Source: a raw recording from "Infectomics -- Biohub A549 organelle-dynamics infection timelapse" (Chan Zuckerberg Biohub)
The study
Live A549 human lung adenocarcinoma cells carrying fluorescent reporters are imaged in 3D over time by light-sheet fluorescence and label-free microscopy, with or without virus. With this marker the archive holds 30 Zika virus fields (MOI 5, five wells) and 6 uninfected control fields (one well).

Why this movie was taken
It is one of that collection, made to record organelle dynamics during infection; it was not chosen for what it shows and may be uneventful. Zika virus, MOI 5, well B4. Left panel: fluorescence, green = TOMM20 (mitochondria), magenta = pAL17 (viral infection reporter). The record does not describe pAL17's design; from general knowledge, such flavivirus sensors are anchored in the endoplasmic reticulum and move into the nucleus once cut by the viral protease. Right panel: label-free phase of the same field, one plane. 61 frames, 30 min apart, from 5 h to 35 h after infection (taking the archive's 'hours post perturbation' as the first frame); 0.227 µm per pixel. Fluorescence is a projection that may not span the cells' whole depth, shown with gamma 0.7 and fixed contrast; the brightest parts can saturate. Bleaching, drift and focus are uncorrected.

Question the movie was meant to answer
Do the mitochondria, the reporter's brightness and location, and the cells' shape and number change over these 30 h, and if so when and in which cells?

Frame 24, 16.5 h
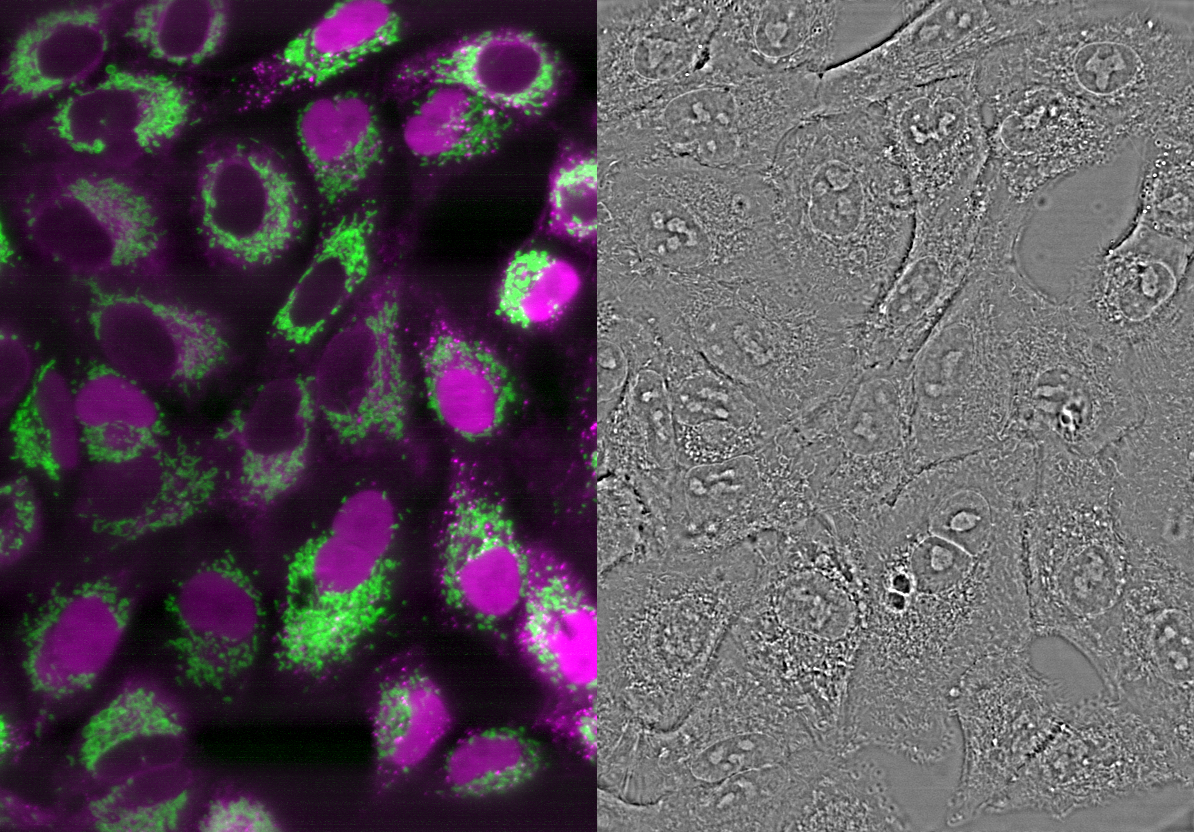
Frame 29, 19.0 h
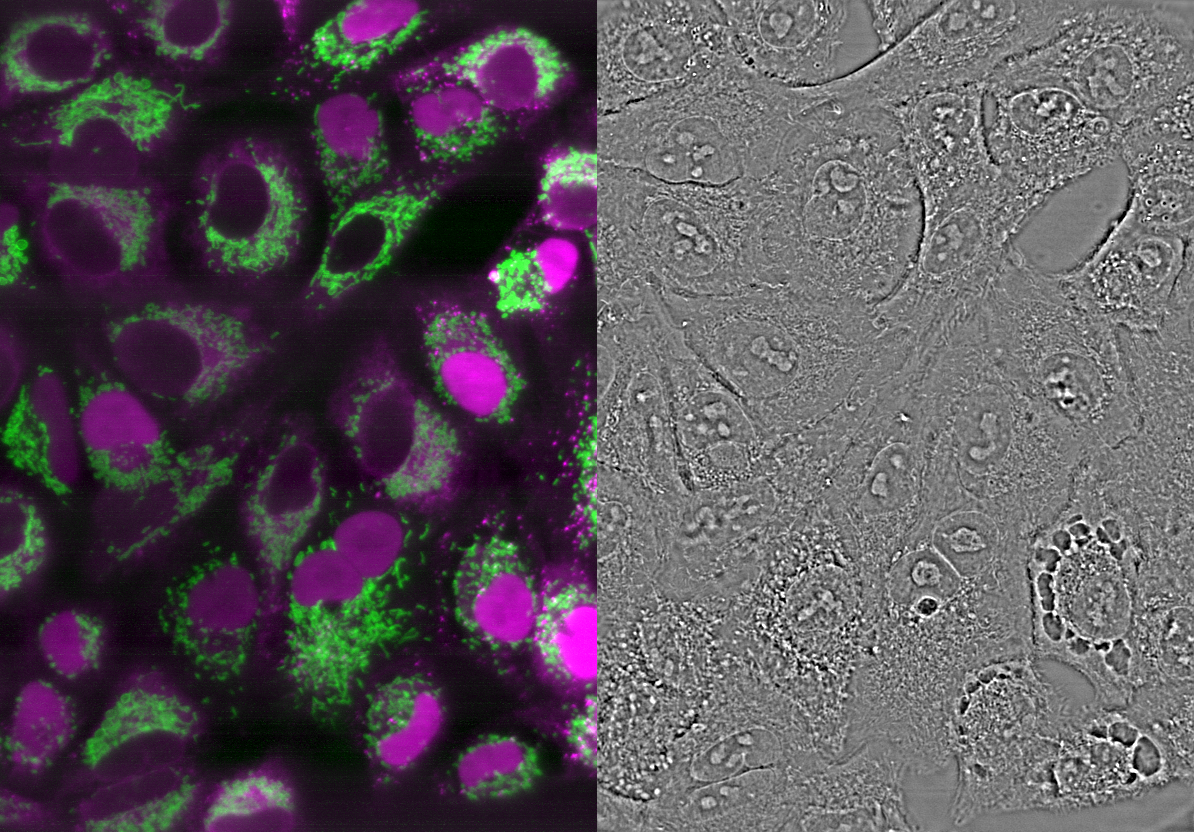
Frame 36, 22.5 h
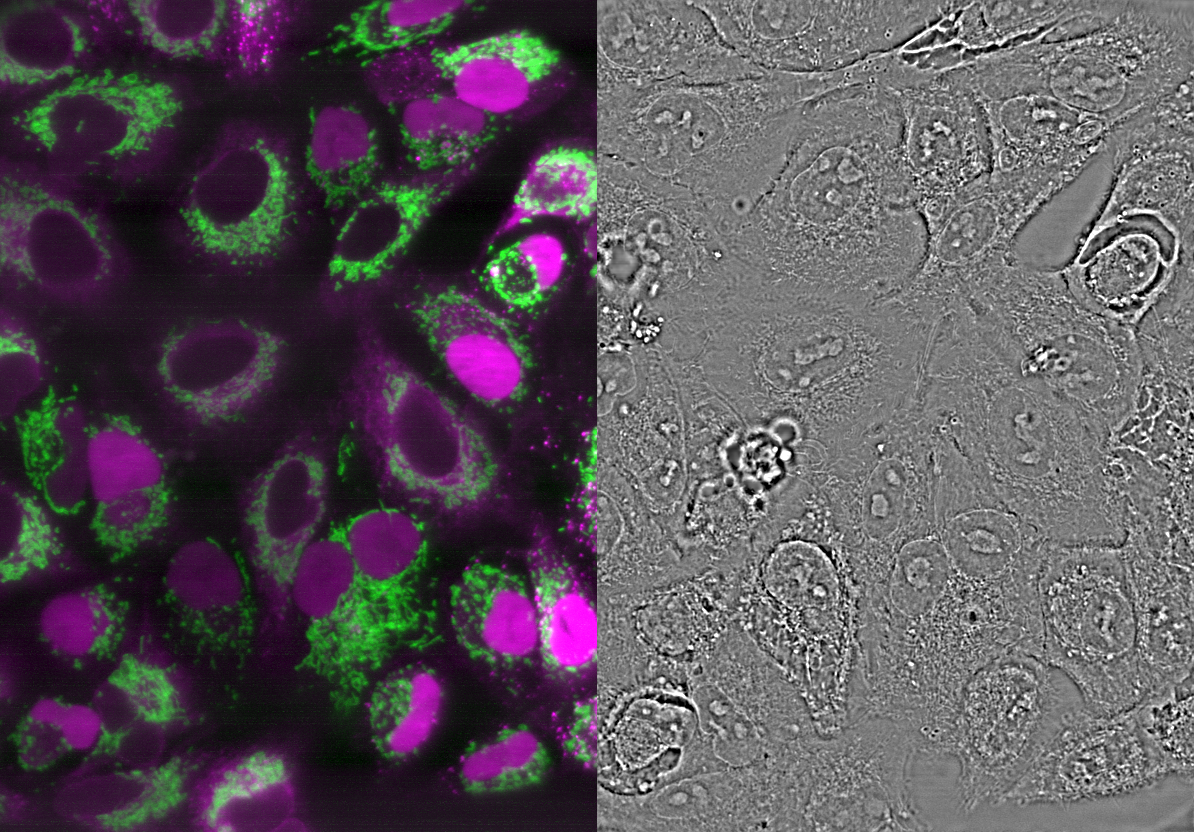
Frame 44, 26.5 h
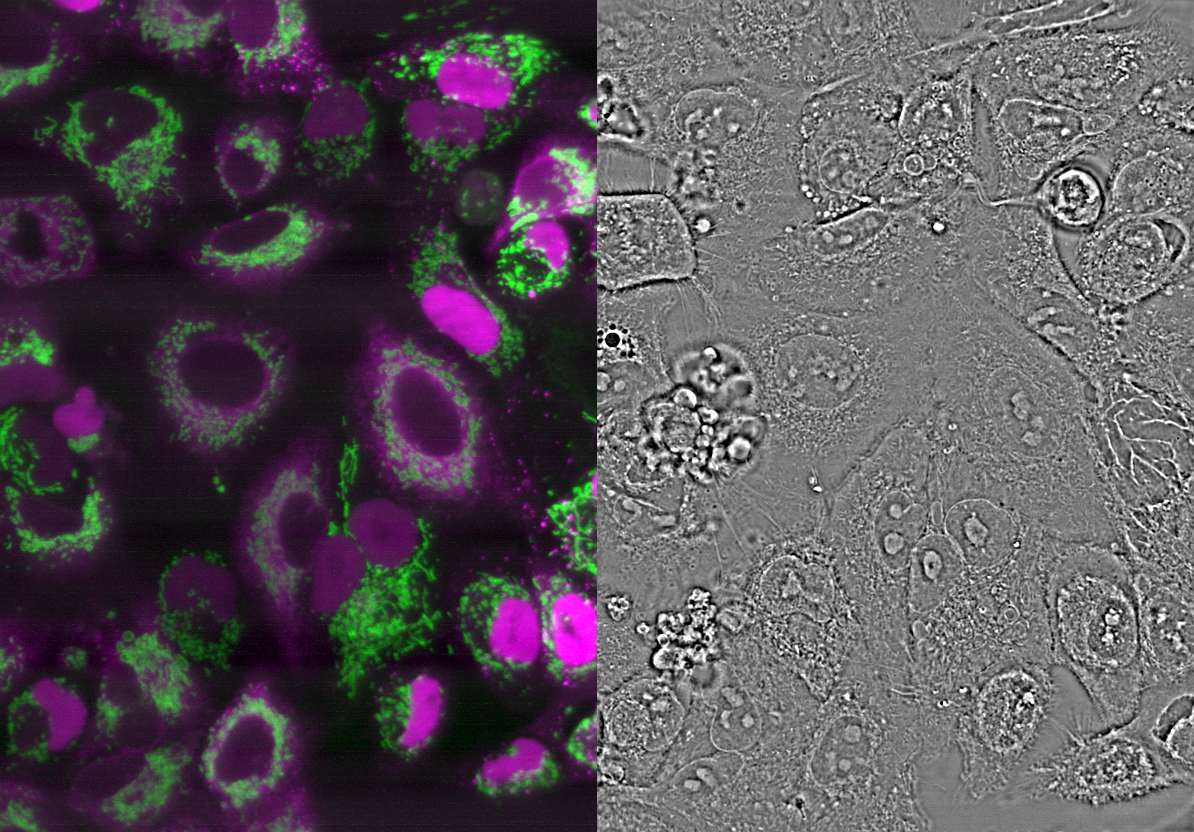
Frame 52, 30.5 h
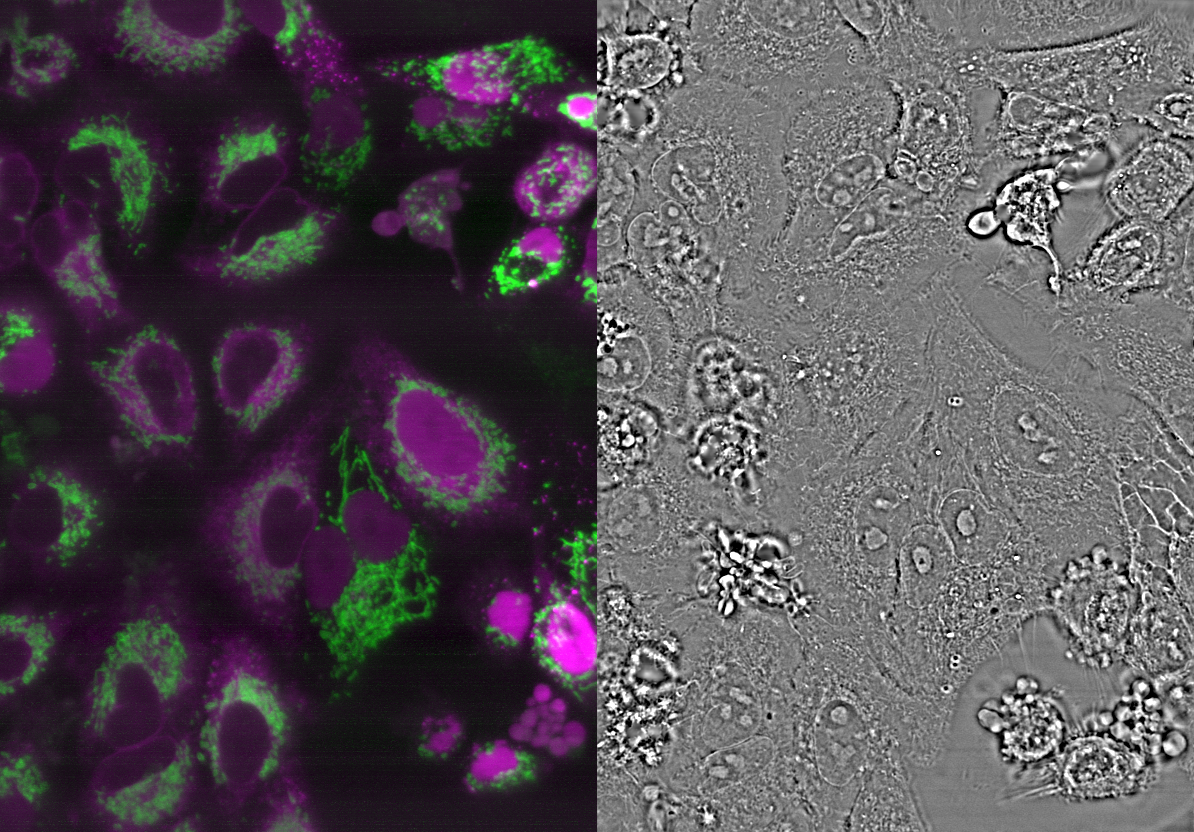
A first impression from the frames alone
Mitochondria form a hollow shell around a large non-nuclear space beside the displaced nucleus, and the cell finally fades as a ghost. Seen: TOMM20 changes from a dense cap to coarse rounded pieces by 17-19 h, then to a sphere with a dark centre by about 20-22 h that lasts about 9 h. The reporter-bright nucleus is pushed to one side. Phase shows concentric and crescent contours around the cell from about 22 h. At 31-31.5 h the cell loses nuclear and mitochondrial signal and leaves a pale ghost, without the blebbing seen in other deaths. Inference: the dark space could be a giant vacuole, an organelle-excluding viral replication compartment, or a sign of partial cell-in-cell invasion (entosis). The lytic-looking end suggests a different death route.

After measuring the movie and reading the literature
Mitochondria form a hollow shell in infected cells
In one Zika-infected lung cell followed over time the mitochondria opened into a shell around a cleared zone beside the nucleus, and four of eight cells scored in another infected well looked alike; this fits the virus's known replication compartment, but no viral label was available to test that.

The tests that would settle this, z-slices and a label for ER, dsRNA or viral protein, cannot be run on these projections. What follows is shape and timing; the cause is inferred.

The cell beside the upper right gap does show a mitochondrial shell. Its TOMM20 cap, already made of coarse rounded pieces, looks solid until about 18 h and opens by 19.5 h around a mitochondria-poor zone that lasts to 30.5 h. The ring-to-centre ratio goes from about 1 at 15.5 h to 4-5 at 26-30 h. Saturation falls meanwhile, so it does not make the late hole, though 17-21% saturated pixels early on could hide an earlier one. Total green also falls, so some hollowing may be lost mitochondria or bleaching.

Two parts of the first description need correction. The lucent crescents in phase lie outside the shell and nucleus, and the shell's interior is granular; yet both appear within about 1-1.5 h, so a common trigger is possible. And the death has blebs: nuclear reporter is mostly lost by 31 h, mitochondria over the next hour, with rounded blebs and a pitted body left.

Does it repeat? A hollowness score above 3 was found in 5 of 23 hand-picked infected caps, the target and 4 of 8 in well B3, and in 0 of 24 control caps. Against this, at 2.5 the count is 6 of 23 versus 4 of 24, A4 has none above 3, and the A4 cell with a plain ring by eye over many hours scored 1.8. The control fields overlap and come from one well, B2 was not scored, and an automatic detector showed no separation. So a strong shell is supported in one other infected movie by score and a second by eye; enrichment in infection is suggested, not established.

The best explanation is the known Zika replication compartment, about 65% likely. It is perinuclear and 50-300 um2 (PMC10754076), toroidal around the centrosome (PMC13517270), and in the nearest paper opened, mitochondria surround but do not enter factories by electron microscopy (PMC8435300). The target's zone encloses roughly 50-95 um2 beside a displaced nucleus. The main rival is an ordinary centrosome or Golgi zone, or a domed cap flattened by the projection. Engulfment by the neighbour is unlikely for the hole but open for the crescents, as are ER-derived vacuoles (PMC6971992).

What is left as new is small: the timing in one living cell, about 5 h after the reporter turned nuclear, and a hint in two cells of mitochondria left in the centre, weak or absent in several frames and possibly a projection effect. The record has no paper. A new case of a known kind.

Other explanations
1) Ordinary centrosome/Golgi zone, or cap geometry in projection (17%): for, 4 of 24 control caps exceed 2.5, A4 infected scores overlap controls, projection can make a ring from a domed cap; against, 0 of 24 controls exceed 3 and the target changes over time. 
2) Stress or dying-cell reorganisation, with loss of mitochondria (8%): for, green signal falls as the hole deepens and the cell dies; against, the state lasts about 11 h, and an A4 cell still has it at frame 60. 
3) Giant fluid vacuole inside the shell (4%): against, granular interior in phase, while lucent spaces in the same cell lie outside the shell; judged by eye, one plane. 
4) Entosis / cell-in-cell as cause of the hole (4%): for, concentric contours, a close upper neighbour, and near-simultaneous onset; against, the hole sits among the cell's own mitochondria beside its own nucleus. Phase around the B3 and A4 ring cells was not examined closely, so their rings do not exclude it. For the crescents alone it stays open (about 25%), beside ER-derived vacuoles or retraction. 
5) Saturation, bleaching or focus artefact (2%): saturation falls as the hole forms, no duplicated frames in 20-57; focus was judged only by eye.

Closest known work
Nearest, PMC8435300 (opened passages): Zika in glioblastoma cells by EM; same: mitochondria surround the viral factory and are not inside it in line #12537; differs: fixed cells, other cell type, and in line #15747 altered ER is close to mitochondria. Left as new: only the hours-scale course in a living A549 cell, in one cell measured. 
PMC10754076 (opened): live super-resolution; ER clusters merge into a perinuclear main compartment of 50-300 um2; no mitochondrial shell in the passages read. 
PMC13517270 (opened passages): toroidal compartment beside the nucleus, centrosome in core, microtubule cage; no mitochondrial label in the passages read. 
PMC8699624 (abstract only): toroidal viroplasm with microtubules in and around it. 
PMC6971992 (opened passages): review citing Monel et al. 2017 on Zika ER-derived vacuoles and paraptosis-like death; a lead for the crescents and the end. Cortese et al. 2017 is known to me only as cited in PMC8435300. 
PMC5977259 (abstract only): mitochondria gather around factories in ectromelia virus, a different virus.

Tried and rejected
A free tracker of the hole wandered off target (not used). An automatic detector of mitochondria-rimmed holes counted nuclei and gaps and gave no infected/control separation (frame 44: 18, 12, 41, 12 in infected, 17, 20 in controls); it did not isolate the visible cases, so it decides nothing. The hand-picked score missed the visible A4 ring (1.8), and its p=0.001 is not relied on (unblinded, clustered, overlapping fields). Rejected: that the phase crescents outline the TOMM20 hole (different places) and that death was without blebs.

